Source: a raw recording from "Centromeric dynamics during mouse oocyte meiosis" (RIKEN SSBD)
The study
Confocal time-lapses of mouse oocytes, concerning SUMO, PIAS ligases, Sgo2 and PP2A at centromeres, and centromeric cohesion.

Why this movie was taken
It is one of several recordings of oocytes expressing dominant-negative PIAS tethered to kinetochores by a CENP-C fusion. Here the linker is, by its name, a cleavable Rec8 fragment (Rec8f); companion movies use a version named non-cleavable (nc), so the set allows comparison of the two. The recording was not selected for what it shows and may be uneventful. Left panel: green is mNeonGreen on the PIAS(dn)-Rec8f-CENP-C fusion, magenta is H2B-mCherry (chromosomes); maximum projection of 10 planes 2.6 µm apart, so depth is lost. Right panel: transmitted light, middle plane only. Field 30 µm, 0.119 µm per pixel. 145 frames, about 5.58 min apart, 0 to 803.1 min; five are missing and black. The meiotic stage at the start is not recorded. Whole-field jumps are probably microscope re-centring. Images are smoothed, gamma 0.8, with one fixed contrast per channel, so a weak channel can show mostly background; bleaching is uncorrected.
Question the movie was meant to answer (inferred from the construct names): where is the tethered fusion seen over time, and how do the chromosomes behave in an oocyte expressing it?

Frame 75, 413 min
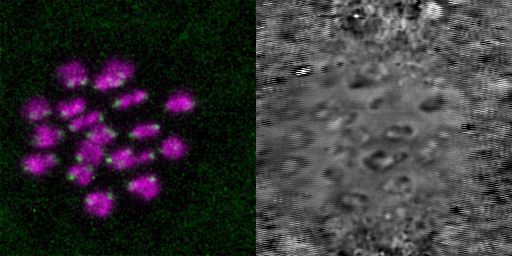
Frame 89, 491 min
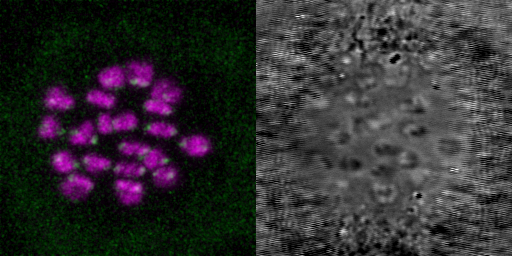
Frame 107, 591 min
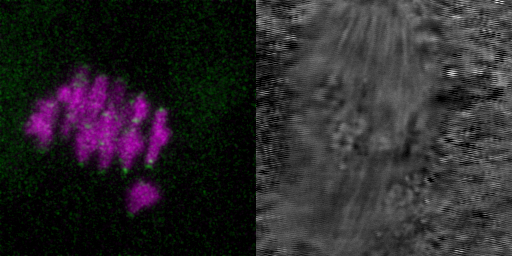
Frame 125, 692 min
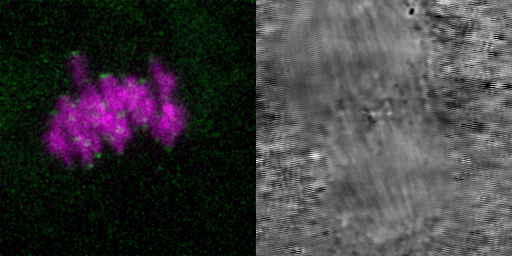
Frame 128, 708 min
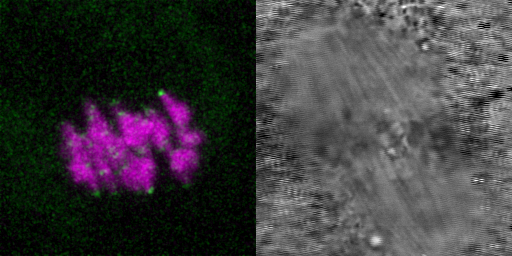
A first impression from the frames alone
The array first shrinks in both directions, then flattens into a plate of unchanged length. Frames: the array is nearly 20 µm wide at 502 min, roughly 16 µm in both directions at 524 min, then about 16 µm long and 8 µm thick at 569 min. The inner rods change axis over the same interval, and spindle fibres become clear in transmitted light from about 547 min. Inference: two steps may be mixed here, a real inward pull on outer bivalents and then either one-axis congression or a disc tipping from face-on to edge-on. The preserved long dimension is what tipping would give. An abrupt change after more than 3 h of little net progress suggests a switch in spindle organisation, such as late pole focusing or elongation.

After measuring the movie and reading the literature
Chromosome array flattens; turning probably contributes
In one mouse egg cell the round cloud of chromosomes flattens within about an hour into a plate of nearly unchanged length, and flat images cannot tell whether a disc turned edge-on or the chromosomes gathered along one axis, though two sister cells show that turning alone can give such a view.

The decisive test, distances in three dimensions, cannot be made on a maximum projection, and the two-dimensional substitutes did not discriminate. So what is seen and what is guessed must be kept apart.

After nuclear breakdown (about 95 min) the bivalents spread, and by about 250 min form a ring with kinetochores facing inward, resembling the known prometaphase belt. From about 300 min the inner ones appear as short parallel rods while outer ones stay round.

The first reader saw the array shrink in both directions, then flatten, after hours of little progress. The flattening is real in this one oocyte: 18.2 by 16.2 µm at 508 min to 16.9 by 9.1 µm at 569 min. The few measurable rods turn from 14° to 67° in four frames, and fibres come into view. The long stall is not supported: the outline fell from 377 to 245 µm² between 268 and 502 min. The early loss of length is one frame step, apparently one outlying bivalent. Fifteen tracked bivalents show stretches of 1.09 and 0.68 by frame 98, but with a large 1.48 µm residual.

Projection itself could make this picture, if a disc turned edge-on. So could true congression along one axis. Planar and rigid models predicted held-out positions equally well; a tilt of about 45° appears only when depth is bounded by assumption; the focus test failed on L26; and tracking was not validated there.

Sister oocytes give evidence both ways. In 2 of 5, an edge-on plate turned rounder and came back: L26 has widths of 10.9, 15.6 and 9.9 µm at frames 84, 90 and 100, and L21 behaves likewise. A third, non-cleavable L4, shows its rods changing direction. All three share L39's recording day; the other two were not assessed for turning. Turning alone can therefore give such a view. But 4 of 5 others also flatten when their plate first forms, L46 with its length kept, and L39 shows no earlier edge-on plate. Its event may simply be late first congression. I put tipping as the main cause at 50%, congression at 35%, and expect a mixture. The driver of any turning is untested.

The nearest paper opened, PMC12457643, describes the spherical spindle, belt, elongation and earlier stretching of inner bivalents. Nothing here is established beyond that. A construct-induced switch is unsupported: no microtubule label, no untethered control, and same-construct L26 was plate-like hours earlier. The source paper was unavailable. The original z-stacks would settle the matter.

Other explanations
(1) First true congression along one axis, with late bipolarisation of a partly bipolar spindle: about 0.35 as main cause. For: inner rods already lay partly in the plane from about 300 min while outer bivalents stayed round; no earlier edge-on plate in L39; 4 of 5 other oocytes flatten when the plate first forms, L46 from 23.2x17.8 to 24.9x10.3 µm between about 211 and 337 min. Those flattenings could include tilt too. Against: the rods turn, and 2 of 5 sisters show turning suffices. (2) Two distinct steps, isotropic pull and then flattening: about 0.08. The long axis does not shrink in frames 92-98, but scaled-rigid fits gave scale 0.93-1.11 at frame 98 depending on the prior, so some contraction is not excluded. (3) Abrupt spindle switch caused by PIAS(dn): about 0.05; no microtubule label and no untethered control. (4) Acquisition artefact (drift, bleaching, missing frames): about 0.02. Projection is different: it may create the apparent flattening, and that is the main explanation above.

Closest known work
Nearest paper opened: PMC12457643 (Kif11-haploinsufficient mouse oocytes; passages read). Same: it describes, citing earlier work, the spherical spindle, prometaphase belt, spindle elongation, bivalent stretching and plate, and inner bivalents stretching before outer ones; in Kif11 heterozygotes inner ones stretch and outer ones do not. L39's inner rods and round outer bivalents resemble this. Differs: 3D spindle measurement and a Kif11 cause; the passages read do not mention a plate turning face-on to edge-on. Left as new: nothing established, only a late-timed example in one oocyte. Abstracts only, not opened: PMC12214816 (MPS1 and timely bipolarisation); PMC5222697 (PIAS/SUMO in C. elegans oocyte congression); PMC8077531 (F-actin and spindle positioning).

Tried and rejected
Feret and hull time course rejected the long stall and the strong form of the two-step shrink. Structure-from-motion: unconstrained rigid fits were degenerate (depth or in-plane sd 15-60 µm; tilt only 2-9°); held-out median errors 0.62 planar, 0.62 rank-3, 0.61 rigid, 0.59 µm scaled rigid (rms 0.96, 8.72, 0.92, 0.80), so no discrimination. Depth-bounded fits allow 42-53° but rest on the prior; some were non-monotonic. Transmitted-light focus test of thickness: did not separate edge-on from face-on frames in L26 as expected, not used. Fibre structure tensor: weak, banding. Several right-hand and left-hand track labels are ambiguous after frame 95, and the top one was placed by hand in frames 96-98. Tracking was not repeated on L26 as a positive control. Later Feret values in L21, L46 and nc movies include division, two masses or field-edge clipping and were not used.

